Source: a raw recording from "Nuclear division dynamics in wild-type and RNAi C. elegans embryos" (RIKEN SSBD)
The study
A collection of 3D time-lapse recordings of early C. elegans embryos, either wild type or with one gene silenced by RNAi, made to measure nuclear division dynamics.

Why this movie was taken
It is one recording of many, one of three listed for RNAi of pcf-11 (R144.2), alongside four wild-type (N2) recordings. It was not chosen for what it shows and may be uneventful. Imaging is label-free differential interference contrast (DIC): there is no fluorescent marker, and contrast comes from optical differences within the embryo. The six panels are six focal planes of the same embryo, 3.5 µm apart, in reading order, so a nucleus can pass from one panel to the next. There are 179 frames, 40 s apart, from 0 to 118.7 min of recording; time since fertilisation is not recorded. Scale 0.158 µm per pixel. Anterior is not marked, and no clock or scale bar is printed. Each frame was shrunk and divided by its median brightness, so overall brightness changes over time cannot be interpreted. 27 frames are missing and appear black; these gaps are not biological events. Structures between or beyond the six planes may be missed.

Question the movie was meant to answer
When and where do nuclei divide in an early embryo after pcf-11 RNAi, and does this differ from wild type?

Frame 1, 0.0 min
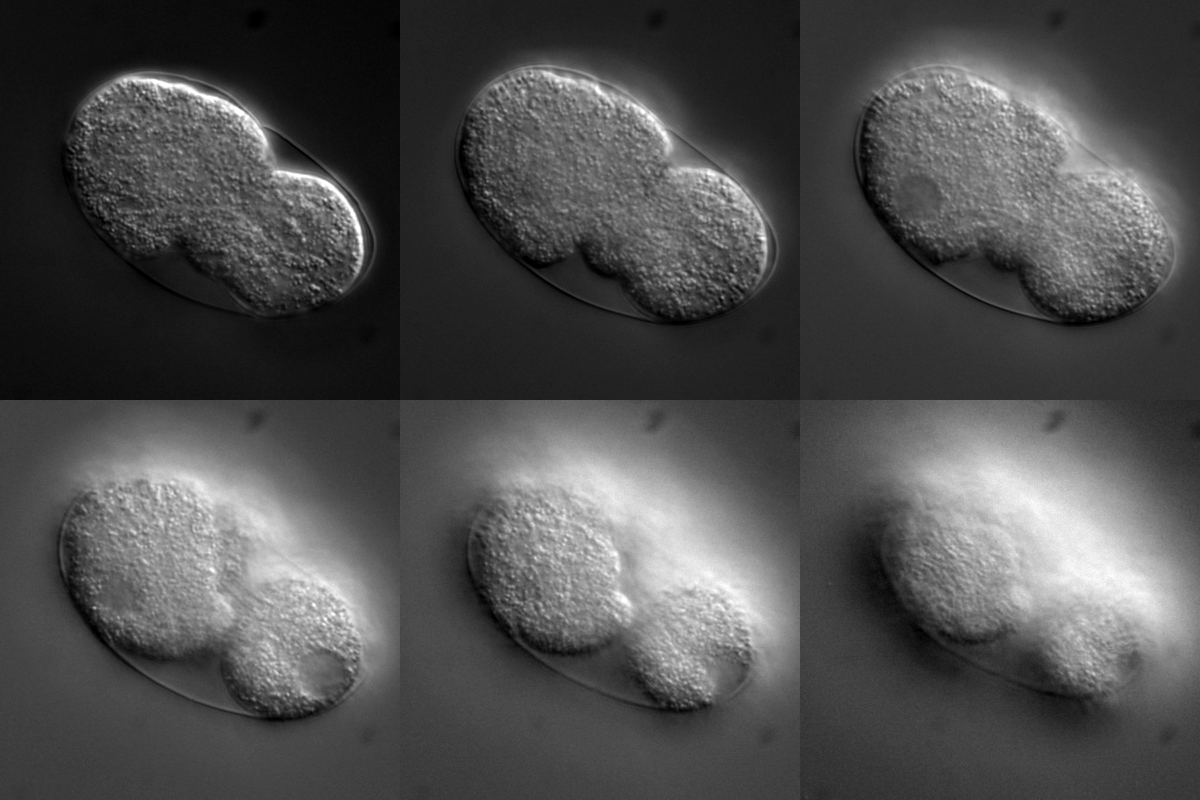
This is an early *C. elegans* embryo inside its eggshell. Yolk granules make the cytoplasm grainy in DIC, while nuclei exclude them and appear as smooth discs. In wild type, the egg and sperm pronuclei form at opposite ends, meet and enter the first mitosis. Cortical actomyosin and PAR proteins polarise the zygote, so it divides into a larger anterior AB and a smaller posterior P1, which then divide asynchronously.

PCF-11 is a conserved factor for mRNA 3′-end processing and transcription termination. The earliest divisions run mostly on maternal products, so its loss could act through oocytes made in a depleted gonad, or later as embryonic transcription begins. Nuclear timing and position are the readout.

The embryo is probably still one cell, at pseudocleavage, when actomyosin contraction transiently pinches the zygote before the pronuclei meet. A deep furrow separates a larger and a smaller lobe, but granular cytoplasm runs continuously between them in the upper planes. One smooth disc lies far out in the large lobe and another against the opposite end of the small lobe, as expected for unmet pronuclei; the latter would be the sperm pronucleus, making the small lobe posterior. First cytokinesis is the alternative. Furrow relaxation and nuclear convergence would settle it.

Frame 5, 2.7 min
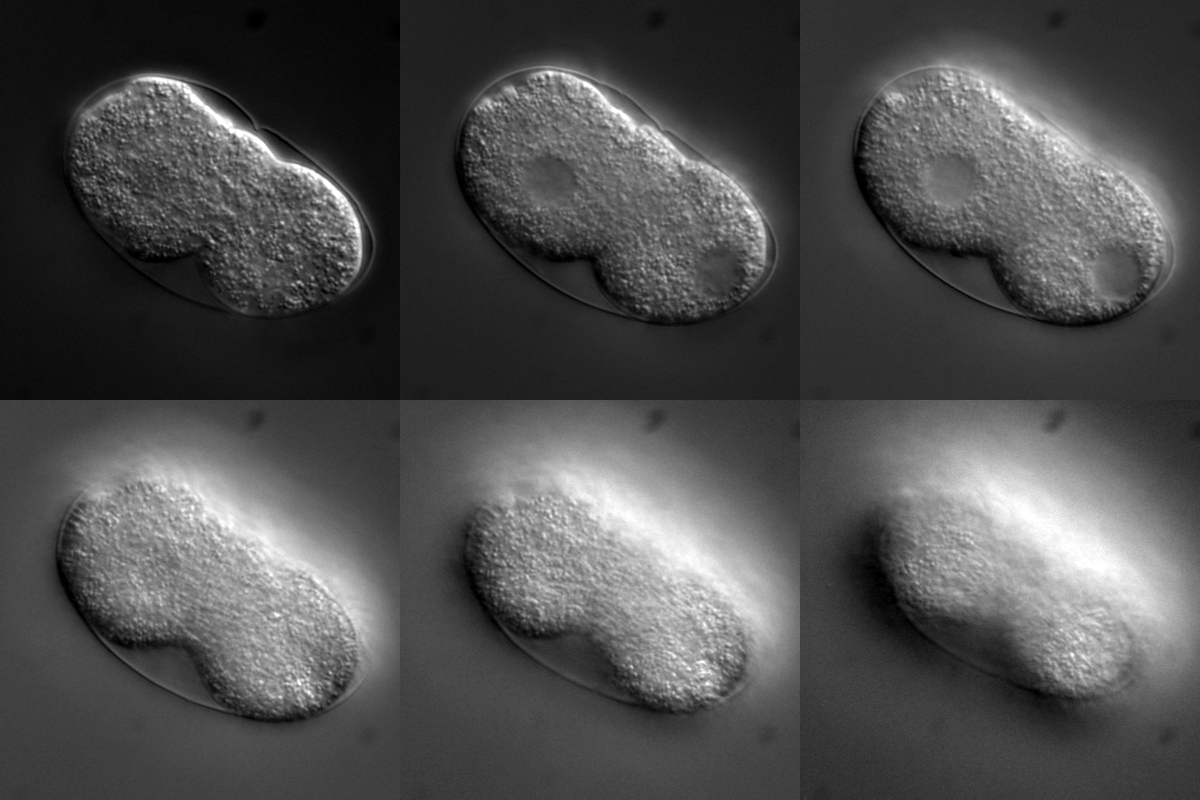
The zygote is relaxing its pseudocleavage furrow instead of cutting itself in two, which supports the one-cell reading and argues strongly against first cytokinesis. The furrow was still deep at 2.0 min, then opened sharply within the last 40 s. One flank is now nearly flat, though the other keeps a notch, and granular cytoplasm joins the lobes even in deep planes that had shown them apart. Actomyosin tension at the furrow is probably falling.

The pronucleus in the large lobe has left the periphery and moved inward by roughly a tenth of the embryo's length, its disc looking larger, through growth, better focus or both. This fits the maternal pronucleus, which in wild type is drawn by dynein along microtubules from the sperm centrosomes. The presumed sperm pronucleus stays near the opposite end but has shifted up about two planes, perhaps carried by cytoplasm as the cell changes shape. The pronuclei have not met.

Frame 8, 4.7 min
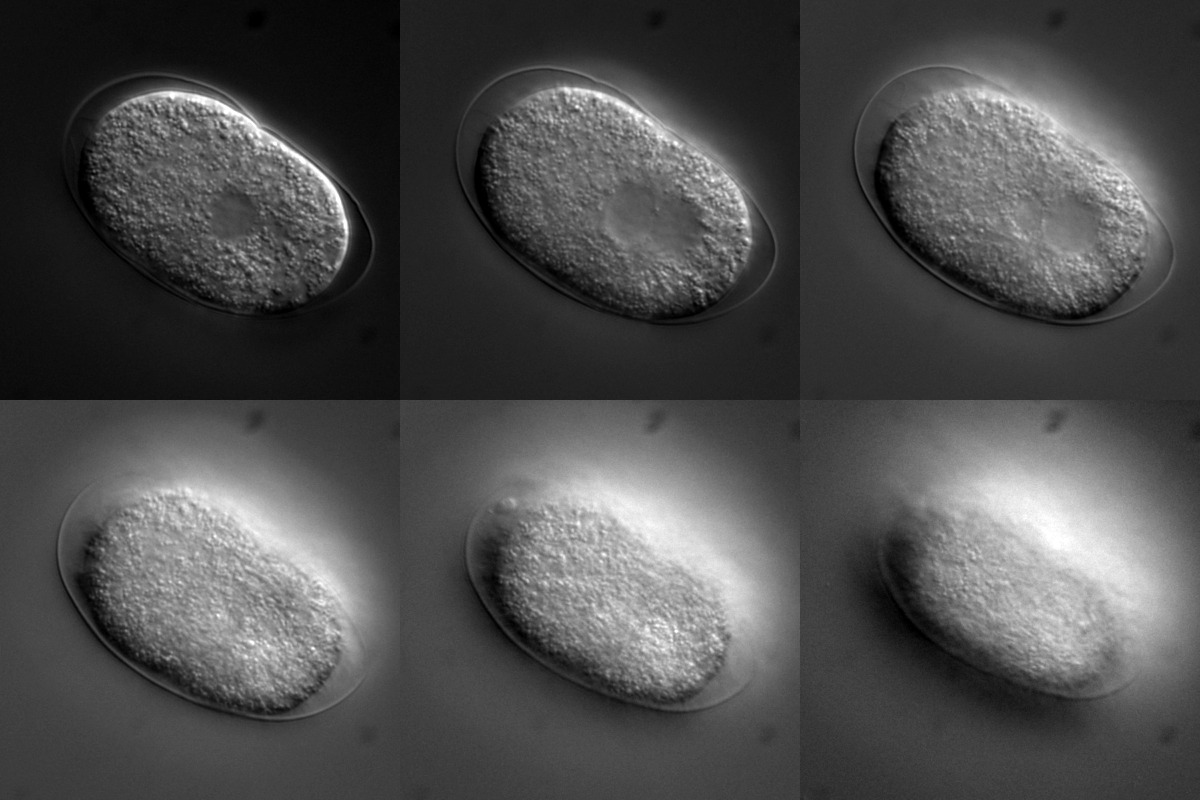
The pronuclei have met, confirming that this is still a one-cell zygote. At 3.3 min they lay well apart, but by 4.7 min they form one elongated clear area about two-thirds of the way to the presumed posterior pole. The zone shifts between neighbouring planes, suggesting two discs side by side and tilted in depth. The presumed maternal pronucleus moved about a fifth of the eggshell's length in 1.3 min, faster than before. This fits the accelerating dynein-driven approach known in wild type as the pronucleus nears the sperm asters. The sperm pronucleus also moved inward, so posterior meeting reflects unequal travel and supports the assigned polarity.

The furrow, already shallow at 3.3 min, has all but disappeared. The zygote is a smooth oval drawn back from the shell at both ends, probably because cortical tension is now more even and rounds the cell. Neither a spindle nor nuclear envelope breakdown is evident. pcf-11 RNAi has not prevented migration or meeting here.

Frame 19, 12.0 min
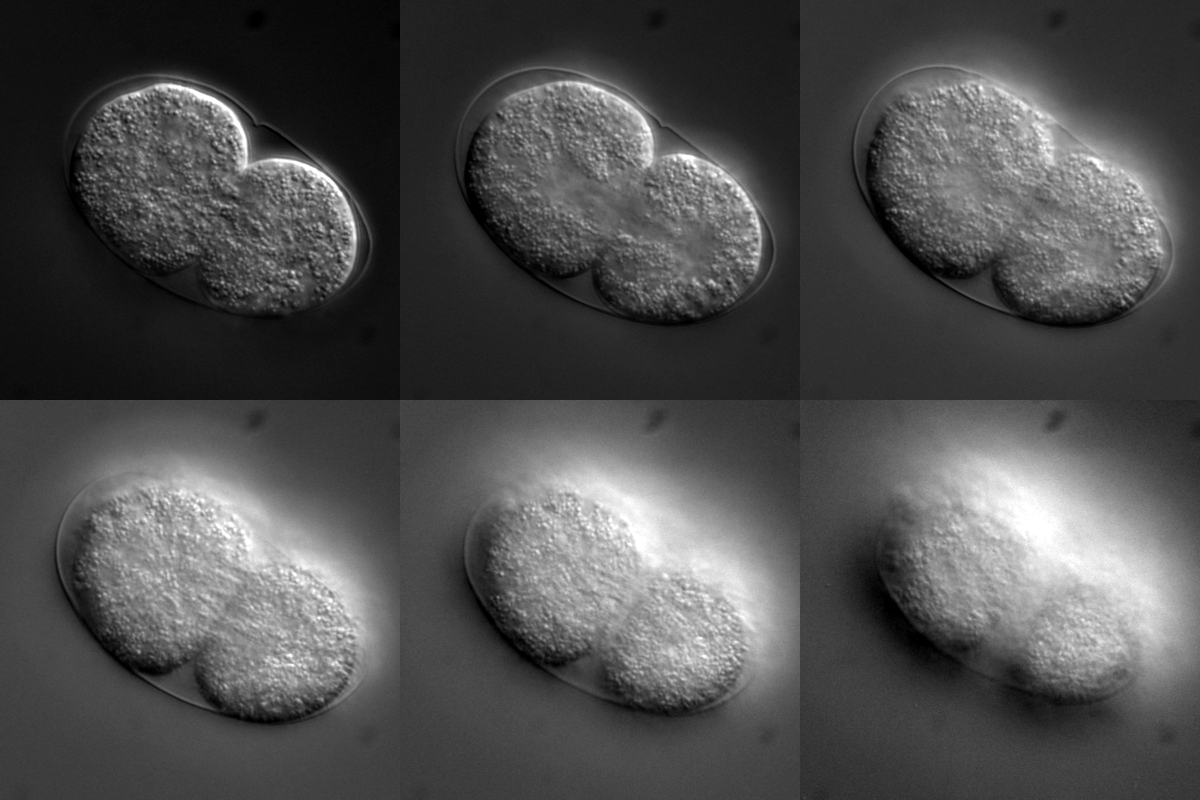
The zygote has carried out its first mitosis and is now dividing unequally. By 7.3 min the joined pronuclei had moved from their posterior meeting site to mid-cell. In wild type, dynein pulling on astral microtubules drives this centration. By 9.3 min a granule-poor zone along the long axis had replaced their discs, so the envelopes had probably broken down and a spindle had formed. This zone was longer at 10.7 min, consistent with anaphase, though DIC does not show the chromosomes.

The furrow then cut in from both flanks within 1.3 min, leaving a larger presumed anterior AB and a smaller P1. This is true cytokinesis, unlike the earlier pinch: a clear strip, probably spindle midzone, runs through the gap between clear areas in both lobes. A boundary crosses the deeper planes, but the second plane is still open, so abscission is unproven. Round daughter nuclei are not yet distinct. pcf-11 RNAi has not blocked centration, spindle alignment or asymmetric cleavage here.

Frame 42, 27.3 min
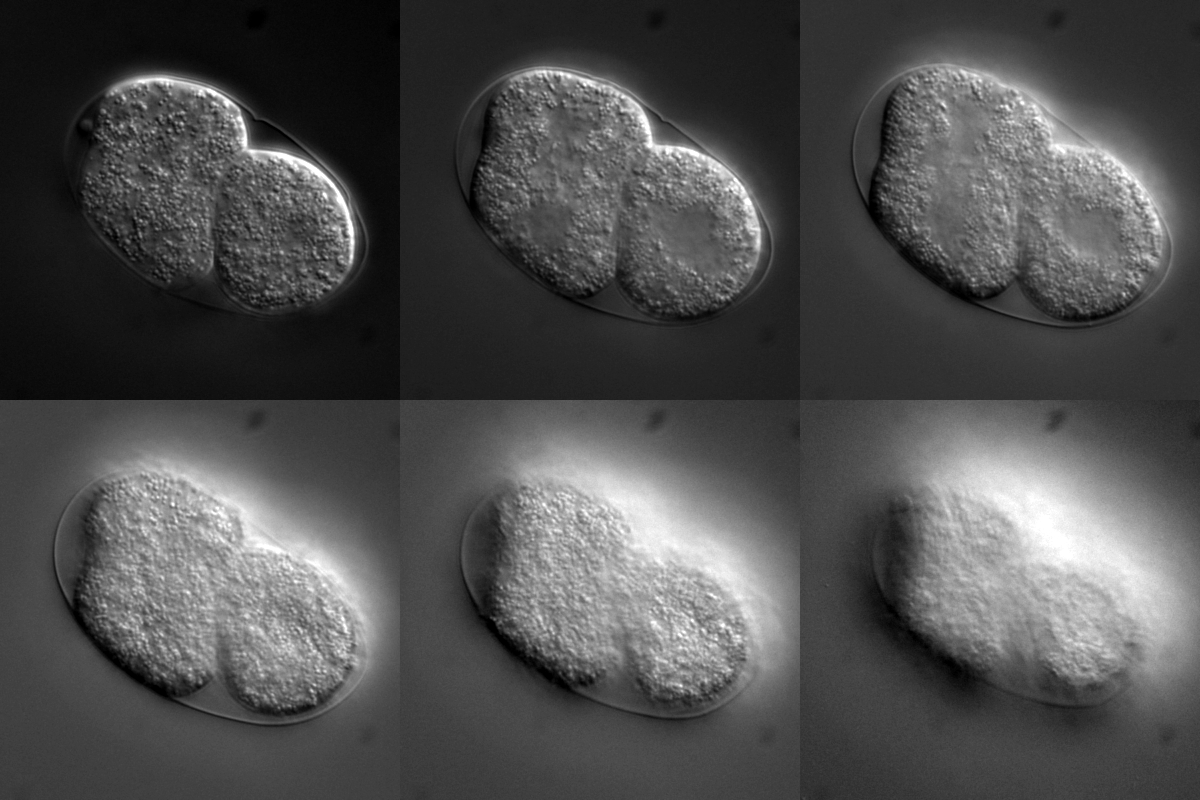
AB has entered its second mitosis ahead of P1, which supports the assigned polarity and shows that pcf-11 RNAi has not abolished asynchrony here. After first cytokinesis, round daughter nuclei formed by 20.0 min: AB's came to lie near mid-cell, whereas P1's sat against the posterior cortex. A boundary now separates the cells in the second plane, where they had still been joined.

AB's disc shrinks and its edge becomes uneven from about 24 min, as in prophase, but a compact smooth zone stays at mid-cell until 26.0 min. Within the next 40 s it gives way to a long granule-poor zone with clear areas towards both ends, spanning AB across the embryo's long axis. The envelope has therefore broken down around this time, and by 27.3 min the spindle is probably in anaphase or telophase. AB has drawn back from the anterior shell and its free side is indented, probably early furrowing.

P1's nucleus moved off the posterior cortex towards mid-cell by 24.7 min. In wild type, this accompanies centrosome–nucleus rotation, which sets a lengthwise spindle. P1's clear zone now has blurred edges, suggesting mitotic entry, but no elongated spindle is evident.

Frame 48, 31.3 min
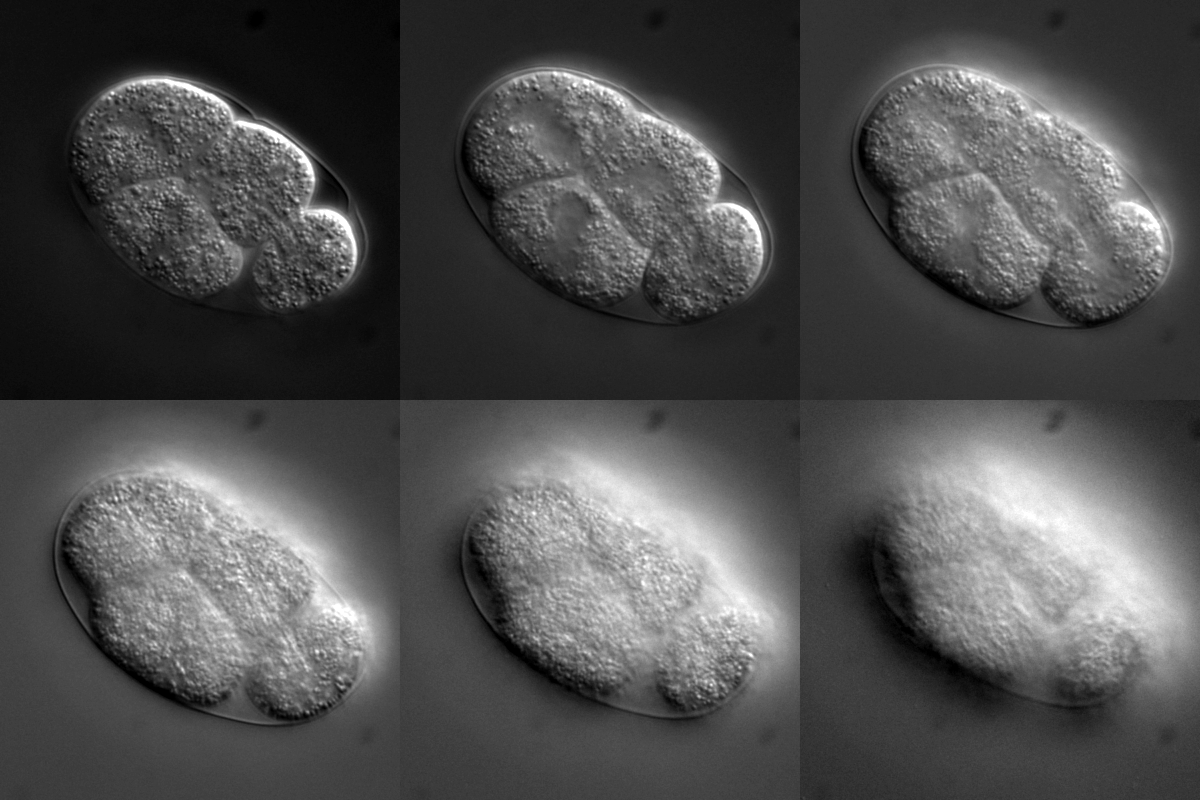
The embryo is completing its second round of division. AB furrowed within 40 s: by 28.0 min a boundary parted its daughters in the deeper planes, while granular cytoplasm still joined them near P1 in the upper ones. By 31.3 min both have smooth discs, so their nuclei are probably re-forming.

P1 followed about 3 min later. Its clear zone lengthened by 30.0 min as the cell stretched along its division axis, probably in anaphase, and by 31.3 min furrows cut in from both flanks. P1 is making a larger presumptive EMS and a smaller posterior P2, still open in the upper planes.

As P1 elongated, its EMS end pushed along one flank and the anterior AB daughter spread into the space at the anterior shell. This skew gives a wild-type-like rhomboid, with presumptive ABp opposite EMS and close to P2. In wild type, ABp–P2 contact allows Notch signalling. The sequence and inequality persist despite pcf-11 RNAi.

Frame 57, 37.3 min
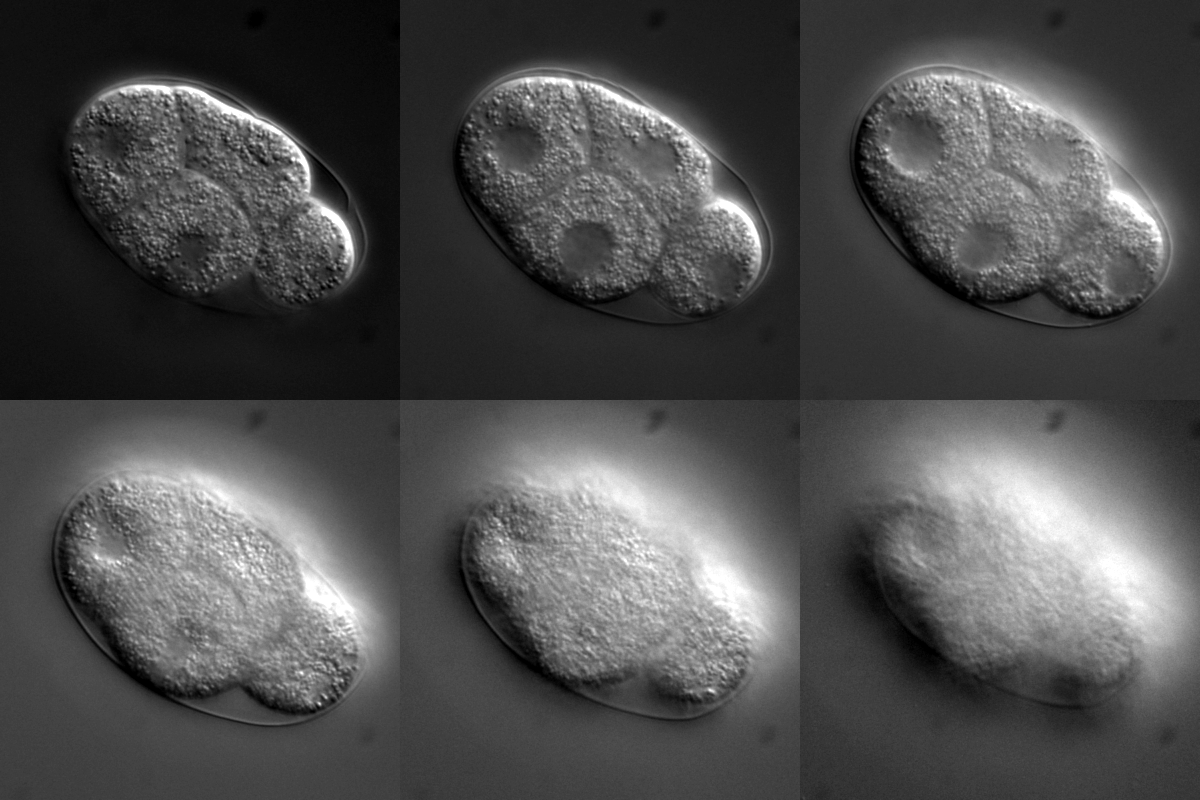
The embryo has become a four-cell stage with all cells in interphase. P1's cytokinesis is largely complete: by 32.0 min a boundary parts EMS from P2 in an upper plane, and no open bridge is evident later. The AB daughters' nuclei are already large and crisp by 33.3 min. The EMS and P2 nuclei sharpen mainly by 35.3–37.3 min, so they trail as expected from P1's later division. P2's nucleus lies towards its outer, posterior side, as P1's did.

The cells then pack together. The cleft between ABa and EMS flattens as their contact lengthens, probably through adhesion and relaxing post-mitotic cortical tension. ABp, at first separated from P2 by a gap, now presses broadly on it, providing the contact that Notch signalling needs in wild type.

After 36.0 min ABp abruptly bulges against its neighbours and its nucleus moves inward from the outer cortex. A cortical tension change or cell shifting in depth could explain this; its intact nucleus argues against mitosis yet.

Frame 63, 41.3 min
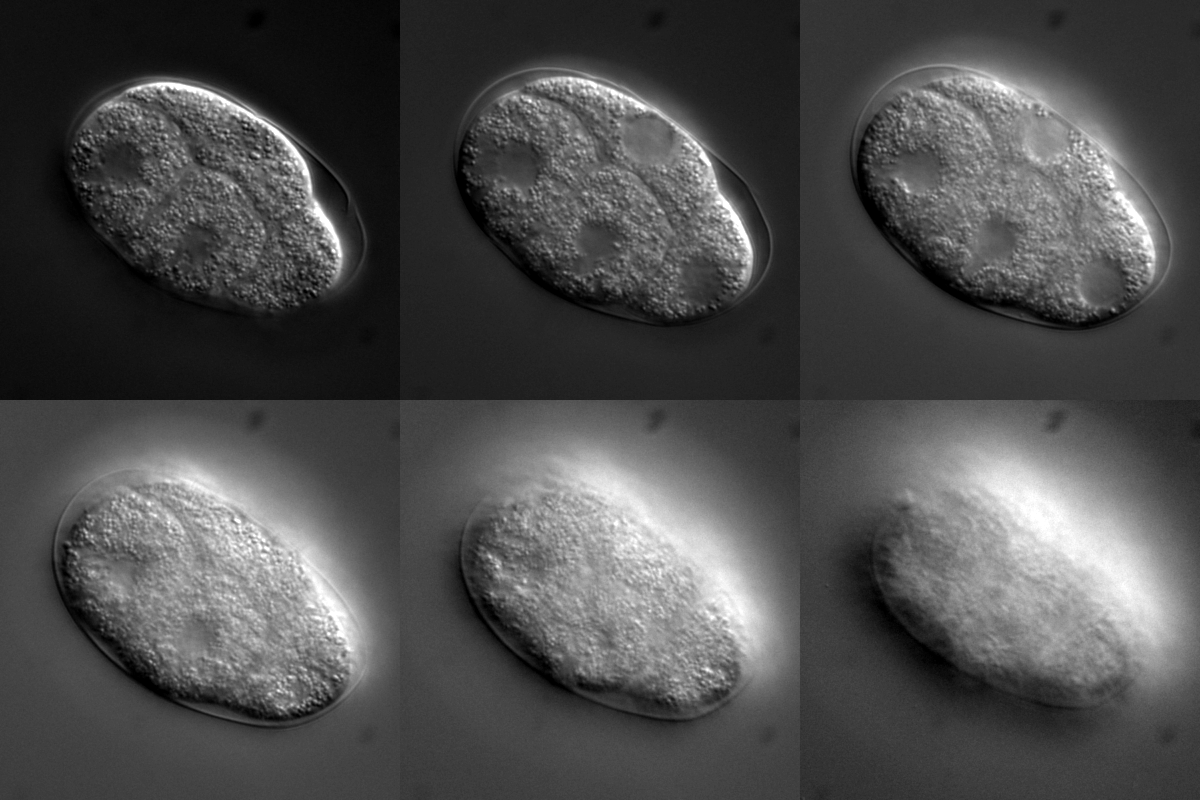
The four-cell embryo is compacting while its nuclei prepare for, but have not visibly entered, the next divisions. P2 changes most: at 37.3 min it was a rounded knob set off by deep clefts, but by 41.3 min it has spread against EMS and ABp, leaving only shallow notches. Adhesion and falling cortical tension probably drive this. In wild type, broad P2–EMS contact supports the Wnt/Src signalling that polarises EMS.

EMS and ABa reshape too. Their once straight boundary now curves around a rounder ABa, with EMS extending anteriorly over it. EMS's nucleus moves about 2.5 µm outward to its flank cortex by 40.7 min. ABp instead stays rounded, and its nucleus keeps the central position it took up just before 37.3 min, so that inward move was lasting rather than a brief excursion.

P2's nucleus looks larger and sharper, probably through interphase growth or better focus. The discs of the two AB sisters, ABa and ABp, have shrunk since 39.3 min and their outlines are uneven. This may be prophase, with centrosomes indenting the envelopes, but a shift in depth could look similar. Their matching change suits the shared timing of AB daughters. No spindle is evident.

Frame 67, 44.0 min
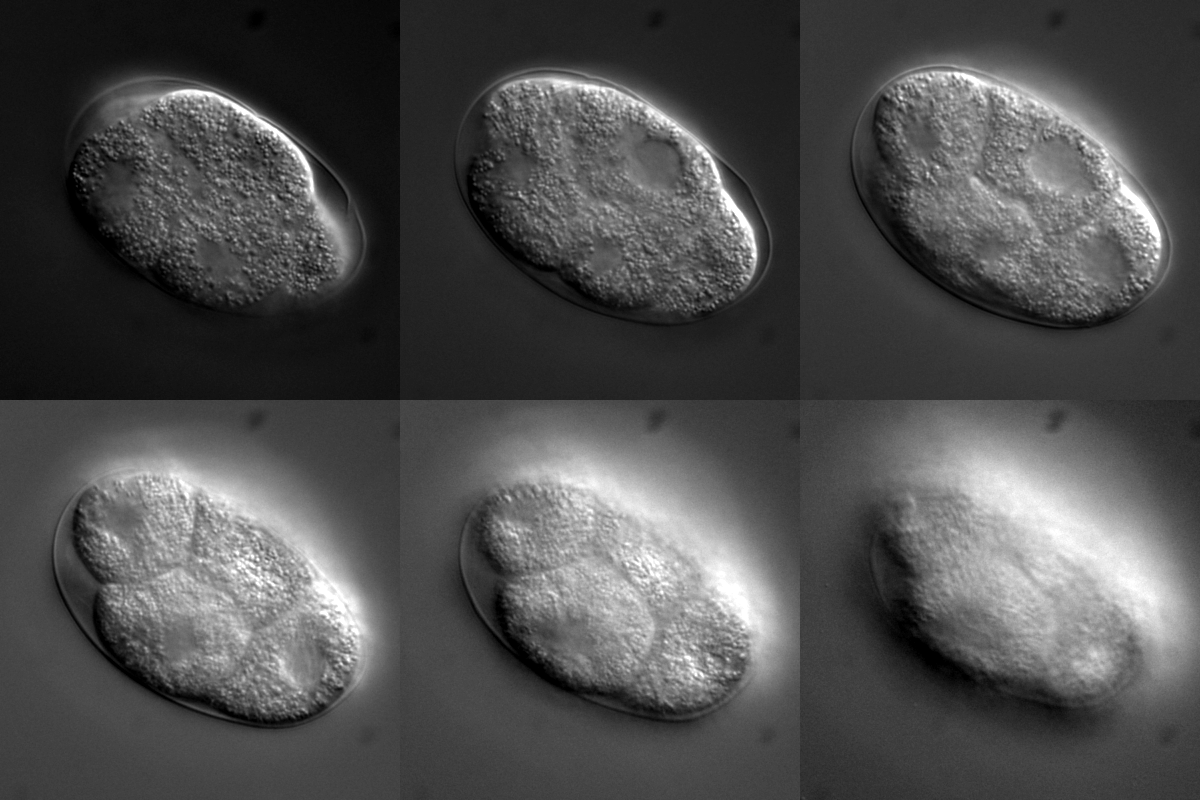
ABa and ABp, the two AB daughters, are probably entering mitosis together. Their small nuclear discs have given way to diffuse granule-poor zones, and in each cell clear areas now appear at both shallow and deep planes. This fits envelope breakdown and spindles tilted along the viewing axis. Between 42.7 and 44.0 min both cells also become rounder in deeper planes and withdraw from the anterior shell, probably through mitotic rounding. Rolling or refocusing may contribute, because all the deep boundaries sharpen. Neither cell shows a furrow.

EMS, on the flank opposite ABp, keeps a large, crisp nucleus, so it is still in interphase. P2's nucleus also persists, now deeper and farther from the posterior cortex.

The two AB sisters therefore share one clock, about 16 min after AB divided, and run ahead of both P1 daughters. This is the wild-type order: AB descendants inherit conditions that favour faster cycling than the P lineage. pcf-11 RNAi has not removed this lineage difference in mitotic entry here.

